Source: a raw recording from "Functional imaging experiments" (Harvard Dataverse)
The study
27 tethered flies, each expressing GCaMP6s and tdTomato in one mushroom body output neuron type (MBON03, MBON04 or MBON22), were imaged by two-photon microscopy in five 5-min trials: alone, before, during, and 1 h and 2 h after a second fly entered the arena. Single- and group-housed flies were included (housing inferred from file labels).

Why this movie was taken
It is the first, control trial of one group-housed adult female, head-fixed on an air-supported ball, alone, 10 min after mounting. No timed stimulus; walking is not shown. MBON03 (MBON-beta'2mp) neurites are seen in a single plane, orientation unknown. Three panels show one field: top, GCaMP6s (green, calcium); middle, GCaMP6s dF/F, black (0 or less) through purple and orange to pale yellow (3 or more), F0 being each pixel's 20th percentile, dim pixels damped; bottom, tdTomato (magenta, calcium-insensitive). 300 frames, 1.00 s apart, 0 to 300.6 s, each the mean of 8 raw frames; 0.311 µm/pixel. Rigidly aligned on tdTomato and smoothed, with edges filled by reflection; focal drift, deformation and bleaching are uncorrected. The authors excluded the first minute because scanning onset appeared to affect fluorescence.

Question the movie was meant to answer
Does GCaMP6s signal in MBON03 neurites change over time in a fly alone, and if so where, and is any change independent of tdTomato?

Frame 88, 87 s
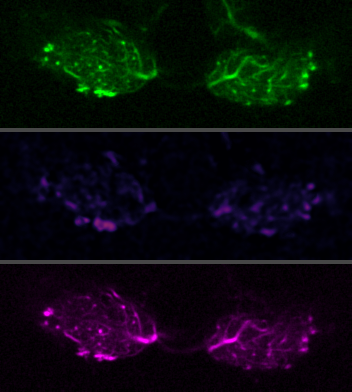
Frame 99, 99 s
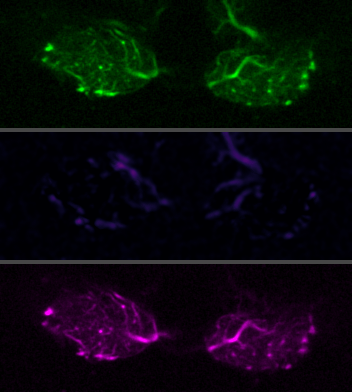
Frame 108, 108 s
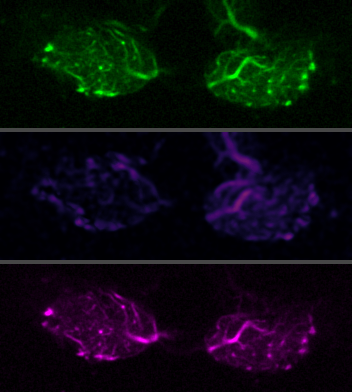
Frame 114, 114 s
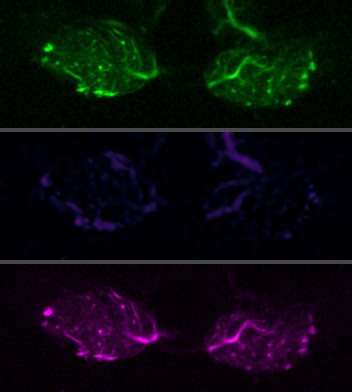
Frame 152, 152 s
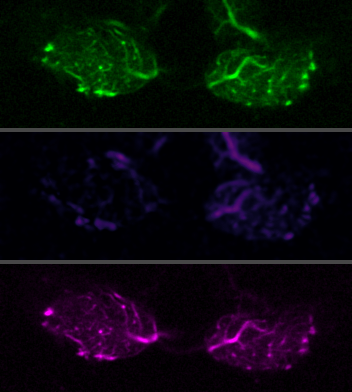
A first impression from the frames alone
One MBON03 brightens nearly alone, and the lead later swaps hemisphere within about two seconds. In the frames, dF/F fills almost the whole bent-branch arbor at 108 s and is largely gone from its twigs by 112 s, while the opposite arbor changes little and tdTomato keeps its pattern. My earlier frame-by-frame notes record the lead passing from the bent-branch side at 120 s to the opposite side at 122 s, with further opposite-side leads at 190 and 277 s. A detector gain change cannot favour one side and then the other. The rise covers the whole arbor rather than a hot spot, which suggests depolarisation of the entire dendrite. Inference: each neuron receives lateralised drive on top of shared drive. The swap could reflect turning or sensory asymmetry on the ball, or reciprocal suppression between the hemispheres, since MBON03 is glutamatergic and glutamate can inhibit through GluCl channels in flies.

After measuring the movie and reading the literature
Twin memory-output neurons brighten together but not equally
In one lone tethered fly, the left and right copies of a memory-output neuron mostly brighten together, but in about a quarter of the fast rises counted over five recordings one side rose without the other.

The cause of the side difference is untested: these movies carry no ball data, depth stack or manipulation. What can be tested is whether the difference is real.

MBON03 is a glutamatergic mushroom body output neuron, one per hemisphere, with dendrite in one beta'2mp compartment (PMC4273437), so the two arbors are probably two neurons. After undoing the display gamma and dividing green by tdTomato, the bent-branch side rises 24% from frame 104 to 108 and the other side 5%, with tdTomato nearly flat. The whole arbor takes part. From 121 to 122 the left jumps 16% in one frame while the right falls 3%, the largest change of its kind in the movie.

The first reader's headline needs narrowing. At 122 the sides are near parity; the left leads modestly by 124. Such swaps occur as often as in random signals with the same spectrum in 4 of 5 trials. Shared activity dominates: detrended left-right correlation is 0.67-0.80 in all five trials. Of 101 distinct fast rises, 23 had no partner rise.

The difference is still more than noise. Interleaved mask halves reproduce it at 0.95-0.98, and filtering one side predicts only 41-65% of the other, against 84-94% between parts of one arbor. A tilt proxy explains 7% or less of it, in a test that would have recovered nearly half. Evidence against: plane-matched frames make 108 only 1.4 SD and 122 unremarkable, frame 277 coincides with tilt, and branch pattern explains 13% in the 2 h trial. A predictor including tdTomato brightness explained 36-54%, which I attribute to green leaking into red without measuring it separately.

Could processing make it? Eight-frame averaging blurs timing below a second, and rigid alignment and a single plane leave tilt uncorrected; neither predicts whole-arbor one-sided green change with flat tdTomato. The excerpt was chosen for being extreme, hence the counts over whole movies.

Shared drive plus a part belonging to each side is supported. Depolarisation of the entire dendrite is inferred from calcium. Strong mutual suppression is disfavoured, since derivatives correlate positively and injected suppression would lower that, but weak suppression remains possible.

The nearest opened paper, PMC10168698, reports side-specific activity with turning in other adult regions. What is left as new is modest and rests on one fly. The deposited treadmill data allow the direct test: left-right ratio against yaw in all MBON03 flies.

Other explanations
1. Tilt or focus as main cause (about 10%): see tests above; single-plane data cannot fully exclude it, and frame 277 is suspect.
2. Reciprocal suppression (about 7%). Against: 1-s derivatives correlate +0.56 to +0.68. Injecting suppression of 0.3 or 0.6 of each rise cuts this to 0.27-0.42 or about 0, and raises partner falls from 12 to 23 or 40. So the test would see strong added suppression, but it cannot exclude weak suppression hidden under shared drive. For: the partner fell in 12 of 101 events; VAR R<-L is negative in two trials (t -2.2, -2.7), though L<-R is positive.
3. Turning or one-sided sensory input (about 25%): untested; the behaviour clips are not frame-matched.
4. Independent input or noise per side without behavioural meaning (about 50%): untested, and the swap rate being as expected from a random signal fits it.
5. Detector gain, bleaching, laser onset: cannot give opposite one-sided changes after 100 s.
6. Off-target neuron in one arbor (about 10%, can coexist): extra labelling occurs with some reporters.

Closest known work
Nearest opened: PMC10168698 (passages). Adult whole-brain imaging during walk; mirrored left/right components and side-specific activation with turning, in IPS-Y, LAL-PS and PPM2-LW. Same: side-specific ongoing activity in walking adults. Left as new: the partial left-right independence in an MBON03 pair, without shown behaviour.
PMC13537232 (passages): larval MBONs preserve odour side, and asymmetric activation biases turning. Differs: larva, odour-evoked.
PMC4416108 (passages): adult M4/6 including MBON-beta'2mp, hemispheres evaluated separately as independent n; no passage found on ongoing left-right correlation.
PMC4273437 (passages): anatomy and transmitter only.
PMC7909955 (passages): atypical MBONs 26, 27, 31, 32 feed steering neurons; MBON03 is not named there.
Abstracts only, not opened: PMC12889419 (preprint of the larval study), PMC13381832 (lateralised sensory control of sociability).

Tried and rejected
- Lead swap as a special event: no more frequent than in surrogates in 4 of 5 trials, and near parity at 122.
- Earlier count of 138 fast rises (partner rose 110, flat 14, fell 14) counted shared events twice; replaced by 101 merged events.
- Predictor with tdTomato brightness: replaced by brightness-free pattern and tilt proxy with a power check. In this movie the pattern predicts tdTomato brightness only at 0.26, against 0.69-0.99 in the others, so the pattern test alone was weak here.
- Sharpness: correlation of the L-R difference with tdTomato sharpness difference was -0.03, -0.27, -0.09, -0.09, -0.29; weak, not zero, in "before" and 2 h.
- R before L: higher correlation at 1 s in all five trials; one fly and 1-s sampling, no claim.
- Green neurite above R: bright near 108 and 117-122, tdTomato/green 0.11 against 0.85 in the arbor; cannot be ratio-corrected, left out.

